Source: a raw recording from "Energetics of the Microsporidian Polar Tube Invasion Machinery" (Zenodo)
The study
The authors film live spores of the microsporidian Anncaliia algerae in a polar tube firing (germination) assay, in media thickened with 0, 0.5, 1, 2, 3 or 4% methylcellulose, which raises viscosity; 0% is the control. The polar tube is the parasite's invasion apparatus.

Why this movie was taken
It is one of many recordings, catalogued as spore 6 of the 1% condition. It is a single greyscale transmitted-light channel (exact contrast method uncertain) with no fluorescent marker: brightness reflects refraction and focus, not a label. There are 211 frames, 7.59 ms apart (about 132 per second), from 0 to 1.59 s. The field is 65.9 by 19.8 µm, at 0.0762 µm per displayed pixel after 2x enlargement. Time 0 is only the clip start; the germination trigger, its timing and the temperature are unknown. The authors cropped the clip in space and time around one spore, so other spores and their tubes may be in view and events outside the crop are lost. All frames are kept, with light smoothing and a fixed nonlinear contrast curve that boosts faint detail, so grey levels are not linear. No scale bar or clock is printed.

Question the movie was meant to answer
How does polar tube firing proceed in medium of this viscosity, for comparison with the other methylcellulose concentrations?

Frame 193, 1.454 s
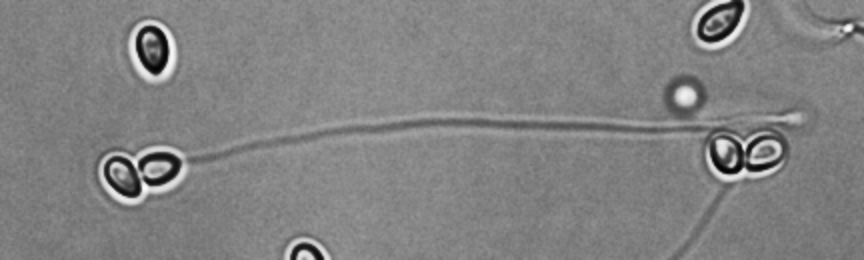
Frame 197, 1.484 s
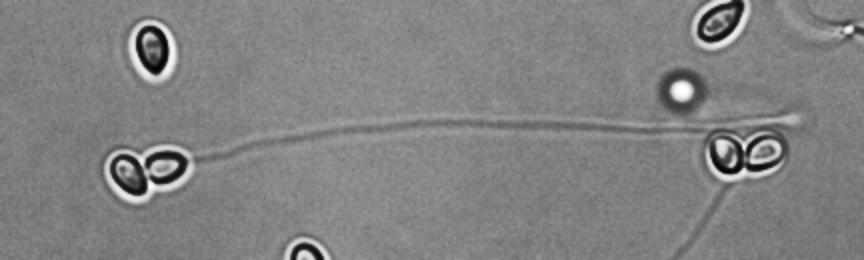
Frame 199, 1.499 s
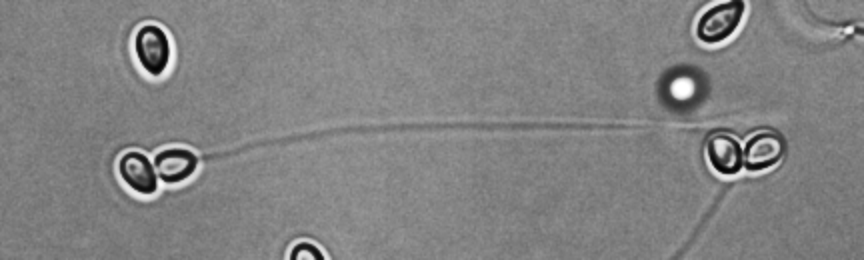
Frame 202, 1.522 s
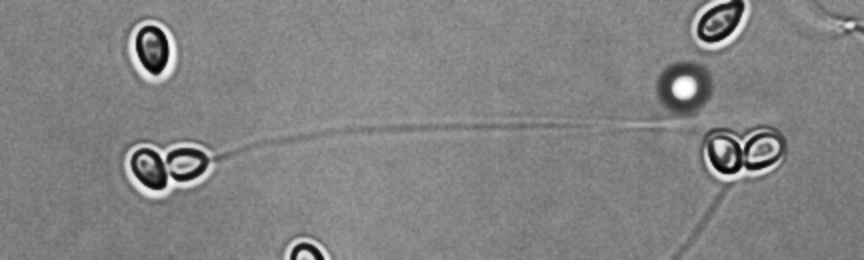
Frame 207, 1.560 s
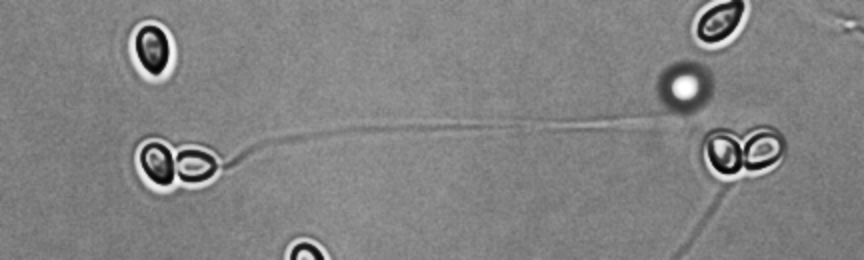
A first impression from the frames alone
A wave of contrast loss runs from spore to tip at about twice the peak firing speed. Seen: shaft contrast falls by about half in a front moving at roughly 0.8 mm/s, against a peak tip speed near 0.4 mm/s, while other spores keep their contrast. Inference: the front could be the rear of the cargo column or a narrowing front as pressure falls. A pressure-release narrowing might be expected to begin at the opened tip, so the spore-to-tip direction favours the rear of the cargo. If so, cargo leaves faster than the tube ever grew, even after much of the drive should be spent, suggesting the closed tip or eversion limits speed rather than pressure.

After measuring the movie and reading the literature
Fired tube fades from spore to tip
In one clearly measured event, as the parasite's contents leave through its long injection tube, the tube fades in a wave from spore to tip at roughly 0.7-0.8 mm per second, nearly twice the tube's own peak growth speed; that this marks the tail end of the cargo is likely but untested.

What cannot be tested comes first: nothing is labelled, there is no focus series, and grey levels are nonlinear, so the cause of the fading is inferred.

A microsporidian spore fires a long hollow tube, waits, and then squirts its cell body through it. Here the tube stops growing, hooks and sits almost unchanged until a round droplet, the released cell body, appears near frame 190. The shaft then fades. The first reader said that the fading runs from spore to tip at about twice the peak firing speed.

In this event it does, nearly. Shaft contrast is flat to frame 190, then steps down by about 40%, first near the spore. Three methods give 0.7-0.8 mm/s and a poorer one 0.58. Peak tip speed was 0.41 mm/s, so the ratio is about 1.8-1.9. Simultaneous and reversed fading fit much worse. A neighbouring tube and spore stay constant and the line narrows rather than blurs. The smoothing, enlargement and contrast curve act alike on all frames and could not create a moving front, though they make the percentages unreliable. Exposure blur can broaden the front. Speeds are projected. A second, nearly simultaneous drop from frame 198 may include focus.

Repetition is weaker. The shaft fades in 4 of 4 other releases, but spore-to-tip order appears at a middle threshold in 3 and at every threshold in none. In two of them the tip side dims first, when the droplet appears. In one clip without release the tube also lost about 30%, slowly. So contrast loss alone is not proof of emptying; the abrupt step is the informative part.

The best reading is that the front is the tail of the cargo column. Its speed predicts exit near frame 200.6, and the droplet's outer ring stops growing at frame 200, although the hook path is a guess. A narrowing wave is the main rival, and both may occur: filled tubes are wider than empty ones in a related species.

The further claim, that the closed tip rather than pressure limits firing, does not follow. The uneverted inner tube already moves at about twice tip speed, and the source paper proposes a fresh late drive.

The nearest paper, the source itself, reports abrupt expulsion of stained nuclei after a pause; its predecessor gives cargo speed as comparable to extension. What remains new is a label-free front, with direction and speed, in one well-measured tube. I found no printed report, but figures and Frixione et al. 1992 were not available. Phase imaging or a labelled cytoplasm at a higher frame rate would decide.

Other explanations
1. Narrowing wave as spore-side pressure is lost, without a cargo boundary: about 25%. For: spore-side start, broad front, known wall remodelling. Against: a relaxing wave should slow and spread; no slowing was seen, but with six points this has little power.
2. Pressure release from the opened tip: cannot explain the main step, which runs the other way, but may be a separate component. In 2 of 4 other releases (spores 5 and 12) the tip side dims by about 20% at first droplet growth, before the rest. This spoils a single-front description in those clips.
3. Focus or tilt: about 8% for frames 192-197 here (line narrows, spore almost still, neighbours constant). More likely for the second drop from frame 198, and possible for the slow fade in spore 13.
4. Simultaneous fading: rejected here; in spores 8, 9 and 12 it is not excluded at every threshold.
5. Lamp, display or splice artefact: under 2%.

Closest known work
Nearest: PMC10942582 (opened): same species and dataset; abrupt second-stage expulsion of stained nuclei. Left as new: a label-free front in the tube shaft, its direction and its speed relative to peak tip speed, in one event.
PMC7526891 (opened): A. algerae, tip Vmax 235 +/- 61 um/s; cargo speed said to be comparable to tube extension; A. algerae tube shortens 3%. Differs: nuclear tracking at 36 ms intervals, no emptying front.
PMC10931468 (opened): Vairimorpha necatrix cryo-tomography; filled tubes over 120 nm with thin walls, empty ones under 120 nm with thick walls. Fits a loss of contrast on emptying; static snapshots.
PMC10865828 (not opened; abstract opening only): polaroplast carried through the tube becomes the sporoplasm membrane.
Frixione et al. 1992 (not available): discharge and sporoplasm expulsion dynamics; may contain a related measurement.

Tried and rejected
Simultaneous and reversed fading, focus, lamp and splice artefacts rejected for the main step. Linear against square-root front motion: the square-root fit collapsed to a line; little power. Threshold timing in other movies: order depends on threshold in all 4, so the speeds fitted there are not relied on; one spore 8 segment even fitted a tip-to-spore order. Spore outline for buckling: no clear change over frames 180-200 (4.2-4.4 um2), segmentation fails from 205. Tip tracking in spore 5 failed; tip peak in spore 12 was 0.44 mm/s, with no usable front speed for a ratio.

